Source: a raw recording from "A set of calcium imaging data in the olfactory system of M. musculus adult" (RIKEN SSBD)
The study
The authors use in vivo two-photon GCaMP imaging in adult mice at several levels of the olfactory system (sensory neuron cell bodies, their axon terminals in glomeruli, mitral/tufted cell dendrites and cell bodies), comparing activity during nasal airflow and during odors.

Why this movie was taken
It is one trial (trial 1, field anterior1) of a series of repeated trials at different airflow rates (50 to 300, probably mL/min); here the rate is 300. It films mitral/tufted cell dendrites in olfactory bulb glomeruli. GCaMP (variant not recorded) brightens when calcium rises. Both panels show the same 509 x 509 µm field. Left: fluorescence in gray, fixed contrast, lightly smoothed. Right: dF/F against the mean of 0-9 s, blurred: black no change, red +30%, yellow +80%, white +150% or more, blue -25%, cyan -50%. 104 frames, 0.429 s apart, 0.0 to 44.2 s, 3-frame running mean. Airflow times are not recorded; onset near 13 s is only inferred from other sampled trials, and the end is unknown. No motion or bleaching correction; single sniffs cannot be resolved, and fast flicker or banding may be aliasing.

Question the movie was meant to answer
Does calcium in mitral/tufted dendrites change with nasal airflow at this rate, and if so where, when and in which direction?

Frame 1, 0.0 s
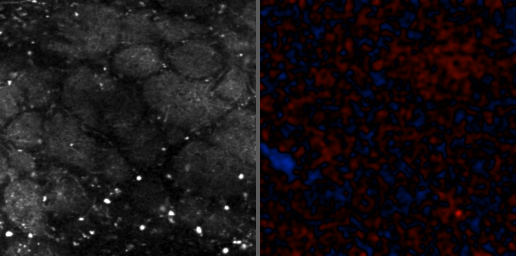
The dendritic tufts of mitral and tufted cells fill the glomeruli here, and they are at rest with some spontaneous activity. Each rounded patch of GCaMP neuropil is one glomerulus, where these tufts receive glutamate from sensory axons that share one odorant receptor. The dim rims between patches are probably periglomerular and other juxtaglomerular cell bodies that lack the sensor. The compact bright spots are unidentified, perhaps autofluorescent deposits or strongly labelled structures, and brightness alone does not make them active.

In other work, many olfactory sensory neurons respond to mechanical force as well as odor, so airflow can drive glomeruli without added odorant. External tufted cells amplify that input, while periglomerular and short-axon cells inhibit it, so dendritic calcium could rise in some glomeruli and fall in others. This trial tests that at the 300 flow setting.

Most glomeruli now sit near their 0-9 s mean, with only speckled noise. One small glomerulus at the field's edge is coherently below its mean, so its calcium is probably higher later in the baseline; an oval, dark-rimmed glomerulus and its surroundings are slightly above theirs. Both probably reflect ongoing or breathing-linked drive, though slow drift could contribute, and neither can be credited to the airflow step, which is inferred to come later.

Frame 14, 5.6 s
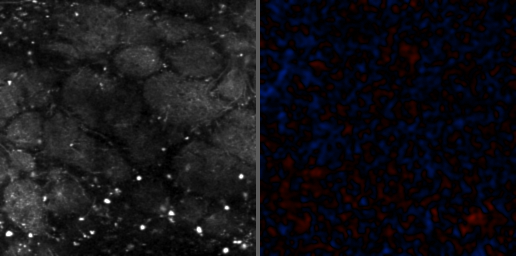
One small glomerulus at the field's edge produces a brief spontaneous calcium transient, well before the inferred airflow step. Its tufts climb from about 10% below their mean at 0 s to about +15-20% at 2.6-3.0 s, are below it again by 3.9 s, and return near it by 5.6 s. This supports the earlier reading that its low start reflected later activity within the baseline.

The signal fills this glomerulus and largely spares its neighbours while the anatomy stays put, which argues against motion. The tufts of its sister cells probably fired together. In other work, bursting external tufted cells, gap junctions and shared glutamate synchronize cells within a glomerulus. A breath-linked volley from sensory axons could also trigger it, and sniff timing is unresolved here.

A small glomerulus in the dim region opposite fluctuates more weakly around its mean. The initial slight excess around the oval glomerulus fades without respecting glomerular borders, so slow drift now looks more likely there. Any airflow response must exceed this patchy background activity.

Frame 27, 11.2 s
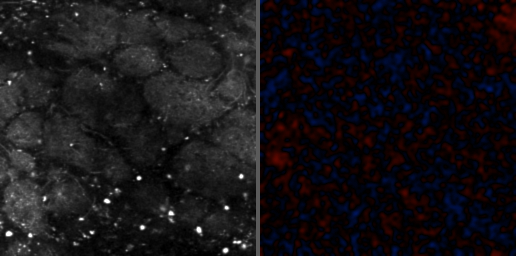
Individual glomeruli keep showing weak spontaneous calcium changes, each on its own schedule and still before the inferred airflow step. The tufts of the round glomerulus beside the oval one sit slightly below their mean at 6.4-7.3 s, begin to rise by 9.4 s, reach only about +5-10% at 10.3 s and are back near it by 11.2 s. Near the opposite edge, two adjoining glomeruli are out of step by a similar few percent: at 10.3 s the larger is raised while the smaller is lowered, then by 11.2 s the smaller rises. Tufts at one corner of the field also brighten at 11.2 s.

These patches largely match glomerular outlines while the anatomy holds still, so local network activity explains them better than drift or motion. The offset timing suggests that each glomerulus bursts semi-independently. Lateral inhibition or different breathing phases, undersampled here, could also produce it. The weak activity in the dim-region glomerulus persists at 6.4 s, then subsides. No field-wide response has begun.

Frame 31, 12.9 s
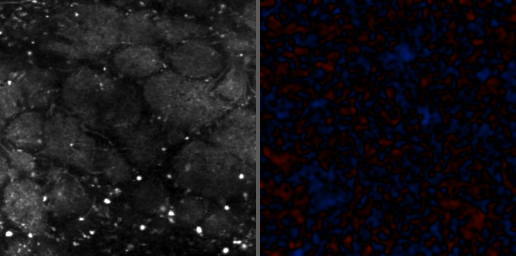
The balance shifts from calcium events toward local troughs, with still no field-wide response. The tufts of the oval glomerulus drop below their baseline mean by 11.6 s, stay low through 12.4 s and have partly recovered at 12.9 s. The round glomerulus with visible radiating dendrites near the opposite corner dips later, from 12.4 s. Meanwhile, the small edge glomerulus that was rising stays raised at 11.6 s and fades by 12.0 s, the corner tufts return toward baseline, and tufts in the dim region rise weakly from 12.4 s.

The dips are shallow, but they persist over several frames and roughly fit glomerular outlines. The simplest guess is a pause between bursts, since the baseline mean includes spontaneous events. Inhibition by periglomerular or short-axon cells could deepen such a pause, but the movie cannot separate the two. The staggered timing argues against a common airflow trigger, although the onset time itself is only inferred.

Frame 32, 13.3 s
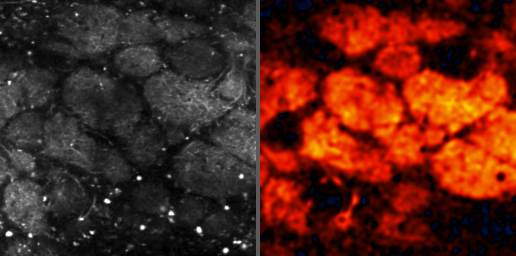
Most glomeruli now switch on together, the first field-wide response, and its timing fits the inferred airflow onset. Within one frame, mitral/tufted tufts go from near baseline to roughly +25-55%, strongest in the large central and edge glomeruli and weaker in the dim region. Frame averaging probably understates the jump. The oval glomerulus reverses its earlier dip. Repeat trials of this field switch on within about one frame of the same time, so a timed stimulus explains the response better than a chance sniff.

Such synchrony suggests a shared sensory volley: airflow probably excites mechanosensitive sensory axons, and external tufted cells may amplify their glutamate. In other work, airflow drove sensory axons in about half of glomeruli but mitral dendrites in about 80% (PMC13116878). Odor traces in the air could also contribute.

The response is selective. The round glomerulus beside the oval one stays near baseline, as does another near the opposite edge. The glomerulus with radiating dendrites is also largely silent, though thin dendrites along its border brighten. Weak receptor drive or lateral inhibition could explain these gaps. Sharp glomerular borders and steady anatomy argue against motion. One compact bright spot stays flat within an active glomerulus, consistent with a deposit.

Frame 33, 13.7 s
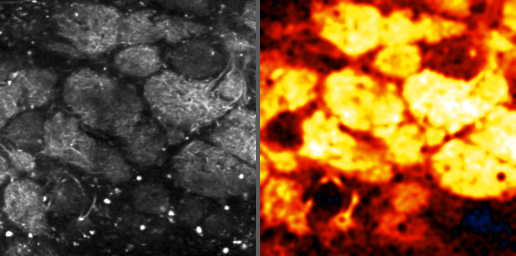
The glomeruli recruited at 13.3 s respond far more strongly now, with mitral/tufted tufts reaching about +80-120% and approaching +150% in parts of the large glomerulus bordering the silent round one. Because the same glomeruli lead, their shared drive is probably still being expressed rather than spreading from one to the next. The three-frame average would smear an abrupt step into a climb like this, so the true rise may be faster.

The selectivity holds. The round glomerulus beside the oval one gains only about +10-20%, possibly scattered light from its neighbours, although one compact spot inside it brightens more and may be an active process. The glomerulus near the opposite edge stays near baseline, as does the one with radiating dendrites, while dendrites along the latter's border brighten further, probably serving active neighbours.

In the dim region, one faint glomerulus dips coherently below baseline as others rise. Lateral inhibition by short-axon or periglomerular cells could explain this, but the dip is shallow and needs to persist.

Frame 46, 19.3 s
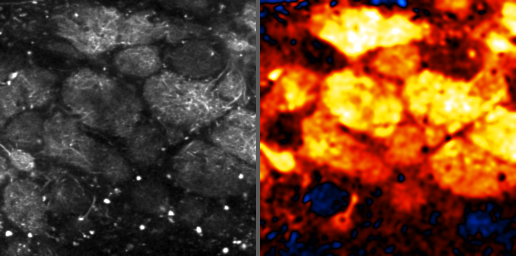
The field-wide response peaks near 14.6 s, with many mitral/tufted tufts at or above +150%, then relaxes into a weaker plateau that changes little after 17.6 s. Sensory adaptation and GABAergic inhibition of axon terminals could reduce the drive this way. The plateau suggests that some input persists, since GCaMP decay alone should keep falling.

Each glomerulus settles differently. The large glomerulus at the edge beyond the oval one stays near +120-140%, and a small edge glomerulus also holds its calcium near +100%; the oval one falls to about +50-65%. The bright glomerulus beside the radiating-dendrite one returns almost to baseline, so its response is transient.

The round glomerulus beside the oval one responds after all, late and briefly: it lags its neighbours by about a frame, reaches about +65-75% at 14.6-15.4 s, then is near +20% by 17 s. Delayed drive quickly curtailed by local inhibition would fit. The radiating-dendrite glomerulus drops coherently below baseline from 15.4 s while a dendrite on its border stays raised, and the dim-region dip also persists. Both fit lateral inhibition, probably by short-axon or periglomerular cells, though lost spontaneous drive would look similar. In other work, inhalation of clean air alone can suppress mitral and tufted cells (PMC6597857).

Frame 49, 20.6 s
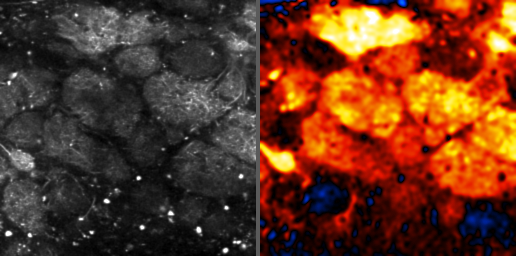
Most active glomeruli start losing calcium again, so the plateau noted at 19.3 s was only temporary. Tufts of the large central glomeruli fall from about +80-100% to +50-80% by 20.6 s, and the oval glomerulus and the tufts beside the central pair also weaken. The decline is graded and shared, which suggests waning sensory drive, through adaptation or presynaptic inhibition, or a trough between breathing-linked volleys. Airflow ending is possible, but a complete loss of input would probably lower all glomeruli together.

Instead, the large edge glomerulus beyond the oval one stays near +100-150%, and the small opposite-edge glomerulus barely changes. Stronger receptor input or sustained external tufted cell firing could maintain them.

The radiating-dendrite glomerulus stays below baseline while its border dendrite fades. The dim-region dip persists and deepens slightly as its neighbours' excitation weakens, so its suppression does not simply track their current activity. Slow inhibition or lost spontaneous input could explain this. A small patch beside it rises weakly from 19.7 s.

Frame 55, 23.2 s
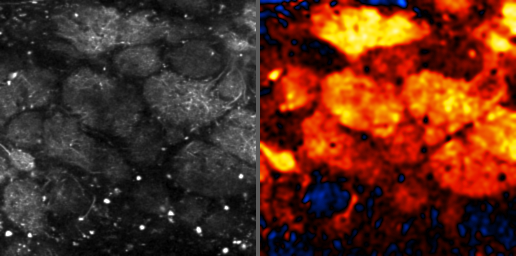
Mitral/tufted tufts in the central glomeruli regain calcium before losing it again, so the decline at 20.6 s was not simply waning drive. The calcium of the large central glomerulus climbs to roughly +80-90% and that of the pair beside it to about +60-65% around 21.5-22.3 s, then both fall to about +50-60% by 23.2 s. Renewed sensory volleys or external tufted cell bursts could drive this slow waxing and waning; aliased breathing could also produce it. The rebound makes airflow ending at 20.6 s unlikely.

The rebound varies in size and timing between glomeruli. The large edge glomerulus beyond the oval one peaks earlier, near +120% at 21.0-21.4 s, then relaxes to about +85%, so even the sustained responses now decline. The oval one recovers more weakly and ends near +40%, the round glomerulus rises slightly near 21-21.5 s and then falls back, and the large glomerulus near the opposite edge barely rebounds.

The radiating-dendrite glomerulus stays suppressed while its border dendrite remains raised. The dim-region dip becomes patchier by 23.2 s, perhaps easing, and the weak patch beside it fades. These different courses suggest input and inhibition balance separately in each glomerulus.

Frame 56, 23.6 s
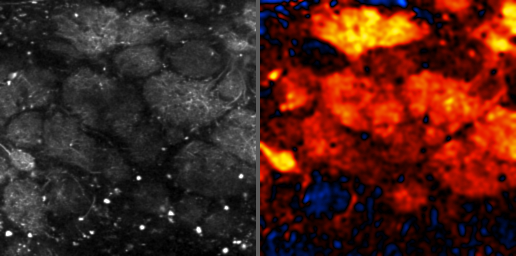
Most of the recruited glomeruli lose calcium together and faster than in the preceding interval, so a shared drive has probably weakened. Mitral/tufted tufts in the central glomeruli drop from about +50-60% to +30-40% in one frame step, and the large glomerulus near the opposite edge falls in parallel. The oval glomerulus sinks to about +15-20%. Frame averaging and slow GCaMP decay would both soften a sharper drop in firing. Airflow ending is now plausible, about 10 s after the inferred onset: repeat trials at this rate fall together at this same moment, as a timed stimulus would make them do and a chance trough between volleys would not.

The large glomerulus beyond the oval one falls from a higher level, about +85% to +65%, whereas the small edge glomerulus loses little and stays near +75%, so external tufted cell firing or residual receptor input may sustain it. One weak glomerulus in the dim region also holds near +20%. The radiating-dendrite glomerulus remains suppressed as its border dendrite fades, so its low calcium has not recovered with its neighbours' decline, while the dim-region dip has returned to baseline.

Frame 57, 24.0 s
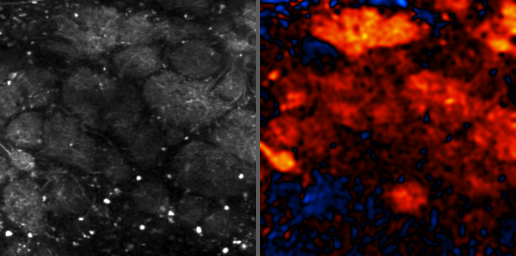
Shared drive to the recruited glomeruli keeps collapsing, and this second steep step makes airflow ending more likely than another trough, though the end time is not recorded. Mitral/tufted tufts in the central pair halve their calcium, to about +15%, while the large central glomerulus beside them keeps somewhat more, near +25%. The large edge glomerulus beyond the oval one and the small edge glomerulus now fall too, to about +45-55%, so the small one was slower to decline rather than exempt.

Other glomeruli go the other way. A round one near the small edge glomerulus climbs from near baseline to about +20%, the weak dim-region one edges up to about +25%, and the glomerulus that dipped during the response rises just above its baseline. The round one climbs at this same moment in three repeat trials, so a chance spontaneous event is unlikely and a response to the end of the drive fits better. Release from lateral inhibition is the likeliest guess: in other work, short-axon cells release GABA and dopamine, which inhibit external tufted cells and then boost their rebound firing (PMC7304284).

The radiating-dendrite glomerulus stays suppressed, and its transiently active neighbour now slips slightly below baseline, probably through lingering inhibition or lost spontaneous firing.

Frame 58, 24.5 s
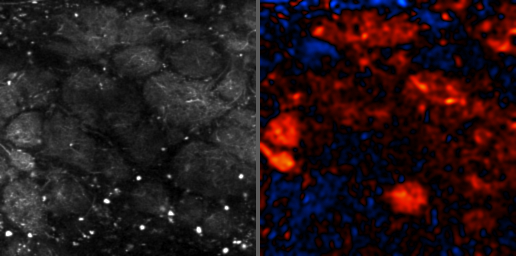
Input to the recruited glomeruli has largely collapsed. The large glomerulus beyond the oval one now drops steeply from about +45% to +15%, while most central tufts are within about +10% of baseline and some patches dip below it. A third consecutive shared step strengthens the case that airflow has ended, though the recorded end is unknown. The large central glomerulus keeps its highest calcium in thin dendritic strands, possibly a few cells still firing.

Several glomeruli are separating from this decline. The round one near the small edge glomerulus climbs again, to about +30%, the dim-region one strengthens slightly to near +30%, and the one that dipped during the response is now about +10%. The small edge glomerulus is falling too, but only to about +45%. Rises against the general fall that recur in repeat trials fit release from inhibition or rebound bursting better than spontaneous events.

The round glomerulus beside the oval one returns to baseline, the radiating-dendrite glomerulus stays low, and a faint area bordering the large glomerulus beyond the oval one drops about 8% below its mean. Lingering GABAergic inhibition or lost spontaneous firing could explain these low levels.

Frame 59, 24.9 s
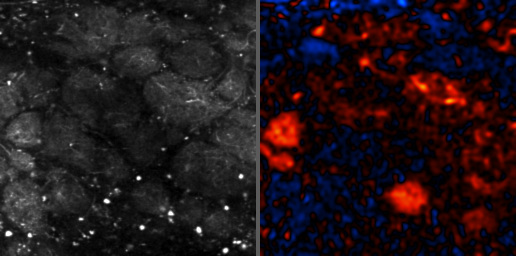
The large glomerulus beyond the oval one nearly completes its decline, its tufts falling from about +15% to +5-10%. The small edge glomerulus drops steeply, from about +45% to +25%. Central tufts change little near baseline, so the recruited network is now settling after losing most of its shared drive, which still fits airflow having ended.

Local activity outlasts that drive. The round glomerulus beside the small edge one and the weak dim-region glomerulus hold near +30%, and the large central glomerulus keeps its raised strands. Continued bursting after release from inhibition could explain this, though slow GCaMP decay would prolong it.

Beside the oval glomerulus, a compact structure is gaining calcium while the neuropil dims, from about +15% at 24.0 s to +35% now, and a thin process leaves it, perhaps an external tufted cell and its dendrite. Its rise begins only as the shared drive falls, which suggests an off-response; in other work, some cells around glomeruli fire at the end of an odor (PMC3578271). The faint area bordering the large glomerulus stays below baseline, while suppression around the radiating-dendrite glomerulus turns patchier, possibly starting to ease.

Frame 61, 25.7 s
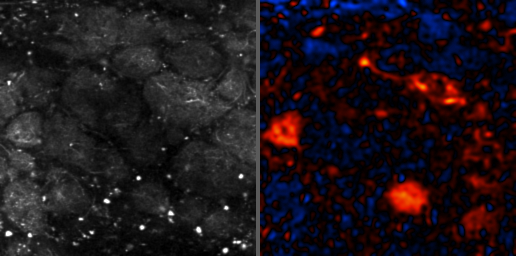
A single probable external tufted cell now stands out as the surrounding neuropil quiets. Its compact cell body beside the oval glomerulus climbs from about +35% to +55%, and a thin process can be followed from it past that glomerulus toward the raised strands of the large central one. The strands could therefore be this cell's tuft, but they hold steady near +40% while the body climbs, so the link is not secure. Intrinsic bursting or rebound after inhibition could keep the body rising after its neighbours stop, and overlapping dendrites could mimic the connection.

The large glomerulus beyond the oval one is now close to baseline, and the small edge glomerulus falls from about +25% to near it, so both slow decliners have finished. Their round neighbour and the dim-region glomerulus instead hold near +30-35%. Calcium this steady is hard to explain by GCaMP decay alone, which favours continued firing there. The round glomerulus beside the oval one stays slightly low, and a patch beyond it dips more coherently, consistent with lingering inhibition or lost spontaneous drive.

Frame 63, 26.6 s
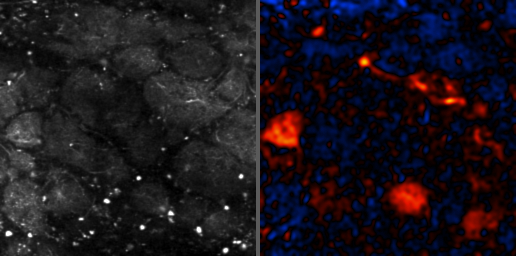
Most recruited glomeruli have settled near baseline, so the remaining calcium is confined to a few independent sources, and the radiating-dendrite glomerulus finally leaves its long suppression. Its tufts edge from around baseline to about +5% by 26.6 s, while its transiently active neighbour stays low. Inhibition may be lifting there first, or spontaneous firing returning; the rise is weak and needs to persist.

The probable external tufted cell's body levels off near +60%. The finer raised branches in the large central glomerulus dim while one thick strand holds, brightest at about +60%, so calcium is becoming less even among these dendrites; weakening input to some branches or faster clearance from thin ones could explain this. The sustained cell-body signal still favours continued firing.

The round glomerulus near the small edge one holds at about +30-35%, whereas the dim-region glomerulus eases slightly, so the two are probably driven separately. The round glomerulus beside the oval one remains slightly low.

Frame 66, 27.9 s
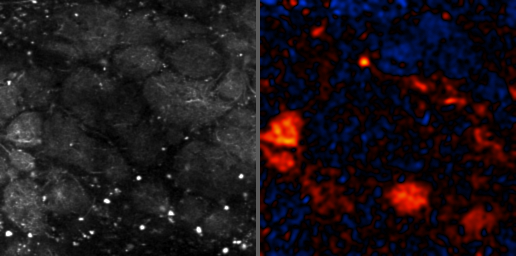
The small edge glomerulus becomes active again about a second after finishing its airflow response, now alongside its round neighbour. Its tufts climb from near baseline at 26.6 s to roughly +20-25% by 27.5 s and hold, while the round neighbour strengthens to about +40%. Two of three repeat trials show a clear second rise of the small one at nearly the same delay, so chance is less likely than a shared release from inhibition or a common weak input. A dark gap separates the two, which argues against scattered light.

The radiating-dendrite glomerulus keeps edging upward across its tufts to nearly +10%, supporting real recovery rather than noise, and the suppression of its transiently active neighbour eases. The faint area beyond the oval glomerulus also climbs out of its dip to about its baseline. The dim-region glomerulus regains about +30%.

Elsewhere the balance goes the other way: the oval and round glomeruli and the patch beyond the round one settle into a broader, shallow dip, probably lost spontaneous firing or lingering inhibition. The probable external tufted cell holds its cell-body calcium near +60% while its process and the strands fade, so either its dendritic drive is weakening first or the strands belong to other cells.

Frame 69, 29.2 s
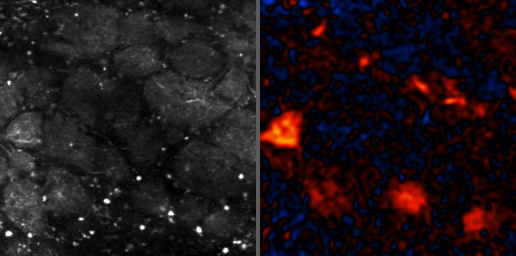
The two neighbouring edge glomeruli uncouple, so their brief coincidence at 27.5-27.9 s was probably not a lasting common drive. Calcium in the small edge glomerulus falls steadily from about +25% to +5-10% by 29.2 s, while its round neighbour holds or slightly strengthens, near +40%. Sustained activity so sharply confined to one glomerulus suggests continued local drive, through external tufted cell bursting or persistent receptor input.

The probable external tufted cell body dims from about +60% to +30%, yet the strands in the large central glomerulus regain calcium slightly, to about +30%. The body and strands have thus moved in opposite directions, which weakens the case that those strands belong to this cell.

The shallow dip over the oval and round glomeruli eases toward baseline, consistent with fading inhibition or returning spontaneous firing. The radiating-dendrite glomerulus keeps its modest recovery near +10%, the dim-region glomerulus eases slightly, and another near the corner beyond it, which was suppressed during the response, reaches nearly +20%.

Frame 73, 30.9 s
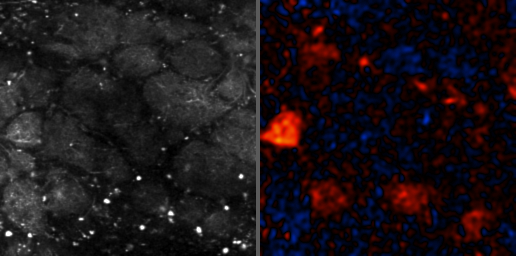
The activity left after the airflow response is winding down, with each glomerulus following its own course. Tufts in the dim-region glomerulus hold near +25% until about 30.0 s, then fall to roughly +15%, and the one near the corner weakens too. The round glomerulus beside the small edge one peaks near +45% at 29.6 s and eases to about +35%, so its local drive outlasts theirs. The strands in the large central glomerulus also fade, to under +20%, consistent with slowing dendritic firing, while the probable external tufted cell body holds near +30%.

The easing at 29.2 s over the oval and round glomeruli did not last: the round one dips first, near 30.0 s, and the oval one is low by 30.9 s. Each shallow dip fits its own glomerulus, so a pause in spontaneous firing or local inhibition is likelier than uniform bleaching.

The radiating-dendrite glomerulus keeps its modest recovery, while its transiently active neighbour stays slightly below baseline, so they are regulated separately. The faint area beyond the oval glomerulus, which lay below baseline just after the response, now brightens to about +10%. The same dip and slow overshoot follow the response in repeat trials, so recovery from suppression explains it better than a chance spontaneous event.

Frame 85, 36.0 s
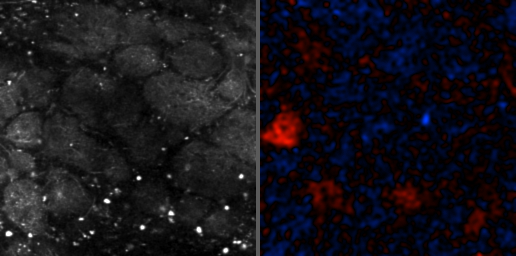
The network keeps quieting toward rest, with little sign of a new shared drive. The round edge glomerulus loses calcium mostly between 31.8 and 32.6 s, from about +35% to +25%, then eases slowly to near +20%. So slow a decline suggests weaker but continuing local firing. Its small neighbour rises to about +15% at 31.8 s and is back below baseline by 33.5 s, probably a brief spontaneous burst; it comes about 4 s after its last rise, a spacing that a slow rhythm or aliased breathing could produce.

The faint area beyond the oval glomerulus fades after 32.6 s, from about +14% to +5%, so its overshoot ends by itself. The dim-region glomerulus holds near +15-20% until about 34.3 s before easing, and the radiating-dendrite one remains modestly raised with a patchier tuft.

The strands in the large central glomerulus fall first, to about +10% by 31.3 s, while the probable external tufted cell body stays near +25-30% until about 32 s and fades by 34.3 s. Their different timing further weakens their proposed connection.

The oval glomerulus's dip softens, but by 36.0 s shallow loss crosses several glomerular borders. Slow bleaching or drift could therefore contribute alongside reduced spontaneous firing.

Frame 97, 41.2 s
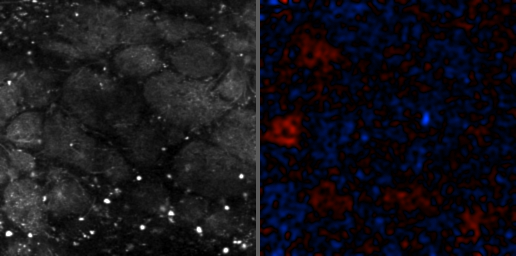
The bulb has returned to resting-style activity, with single glomeruli making weak, independently timed calcium changes and no new field-wide drive. The round edge glomerulus slips to about +15% by 38.2 s, recovers to +20% at 39.0-39.5 s and eases to about +10% by 41.2 s. This waxing suggests continued local firing rather than leftover GCaMP decay. Its small neighbour dips at 36.9-37.8 s, rises to almost +10% at 39.0 s and dips again at 40.3 s; the two rise together near 39 s, but only the small one falls below its baseline, so local drive still dominates.

The dim-region glomerulus peaks near +12% at 38.6 s and then weakens, while the radiating-dendrite one fades from about +8% to within a few percent of baseline and stays there. Independent, dwindling spontaneous activity explains this more simply than mutual inhibition. The faint area beyond the oval glomerulus stays modestly raised, at about +5-8%.

The oval glomerulus remains slightly low until 38.2 s and recovers by 39.5 s. Such reversibility favours a pause in firing there over bleaching, although the shallow loss elsewhere could still include drift.

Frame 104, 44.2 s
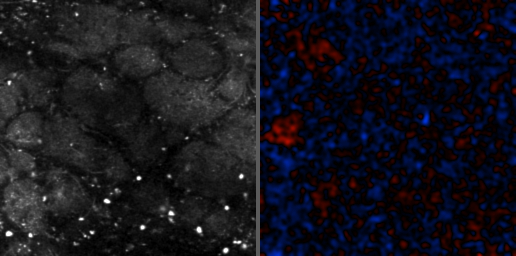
The bulb ends the trial in resting-style activity, with brief local events and no second shared drive. The small edge glomerulus fires one more weak transient, its tufts rising from 41.6 s to about +10% at 42.1-42.9 s, fading by 43.8 s and ending below baseline. It comes about 3.5 s after its previous rise, which resembles a slow local rhythm, though aliased breathing could produce the same spacing. Its round neighbour peaks at 42.1 s, near +15%, slackens around 43.3 s and ends near +10%. This coincidence hints at a weak common input, but the different endings still favour mainly local drive.

The corner glomerulus fades from 42.1 s, and the dim-region one sinks into noise by the end. The radiating-dendrite tuft stays within a few percent of baseline, its neighbour stays low, and the faint area beyond the oval glomerulus persists near +5%. A faint loss across borders could be bleaching or drift.

Overall, calcium rises in most glomeruli from 13.3 s and largely reverses by about 25 s, while a few fall. Repeat trials switch on and off at nearly the same times, which supports airflow as the cause, but the airflow times themselves are not recorded.

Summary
Mitral and tufted cells send dendritic tufts into glomeruli, where sensory axons sharing one odorant receptor excite them and local interneurons inhibit them. Until about 13 s, single glomeruli produced weak, independently timed calcium events, such as the small edge glomerulus at 2.6 s. At 13.3 s most tufts gained calcium together, peaking near 14.6 s, many at or above +150%. Calcium then relaxed to an uneven plateau that waned and rebounded around 20-23 s. Adaptation, inhibition and fluctuating breath-linked input could all shape this course. The radiating-dendrite glomerulus fell below baseline from 15.4 s. From 23.6 s the recruited glomeruli lost calcium steeply, and most neared baseline by about 25 s, with the slowest reaching it by about 26 s. A few sources rose as the drive fell: the round edge glomerulus, the dim-region and corner glomeruli and one probable external tufted cell body. By 41-44 s only weak local activity remained, resembling that before the response.

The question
Largely answered. Dendritic calcium clearly changes: it rises in most glomeruli from 13.3 s (strong at 13.7 s, peak near 14.6 s) and mostly reverses between 23.6 and about 25 s. The direction differs by glomerulus: central and edge glomeruli rise strongly; the round one beside the oval one rises about a frame late, to about +70% at 14.6-15.0 s, and soon fades; the radiating-dendrite glomerulus (15.4-25.3 s) and the corner patch of the dim region (13.7-23.2 s) fall 5-9% below baseline; and the round edge glomerulus rises mainly afterwards. Pre-onset events were local and weaker, and steady anatomy argues against motion. Three repeat trials at this rate give the same onset, the same steep fall and nearly the same pattern across glomeruli, so chance sniffing is an unlikely cause. One trial each at 50 and 100 has a similar early peak but little or no plateau in most glomeruli, suggesting that a higher rate sustains the response. The airflow times remain unrecorded, and odor traces carried by the air cannot be excluded.

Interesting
1. The round edge glomerulus gains only about +15% at the peak, rises from 23.6 s as others collapse, reaches about +45% at 29.6 s and outlasts them to 44.2 s. The rise recurs at the same moment in three repeat trials, and more weakly at 50 and 100, so it is probably an off-response rather than spontaneous firing. Release from lateral inhibition is the likeliest cause, but is not shown: in other work, short-axon cell GABA and dopamine give inhibition, then rebound in external tufted cells (PMC7304284). Test: vary airflow duration, then block GABA receptors locally.

2. The dim-region patch that dips from 13.7 s overlaps the corner glomerulus that rises to nearly +20% by 29 s, and the sequence recurs in repeat trials, suggesting suppression followed by rebound. Confidence is moderate: the signal is weak. A faint area beyond the oval glomerulus similarly dips after 24 s and overshoots near 32 s. Test: silence short-axon or periglomerular cells.

3. One compact body beside the oval glomerulus climbs from about +15% at 24.0 s to +60% at 27 s, with a process leading toward strands in the large central glomerulus. It may be an external tufted cell firing after its input falls; two of three repeat trials show the rise clearly. The body's signal is convincing, but the connection is doubtful because body and strands follow different courses. Test: sparse labelling, a z-stack, and targeted recording with glutamate receptors blocked.

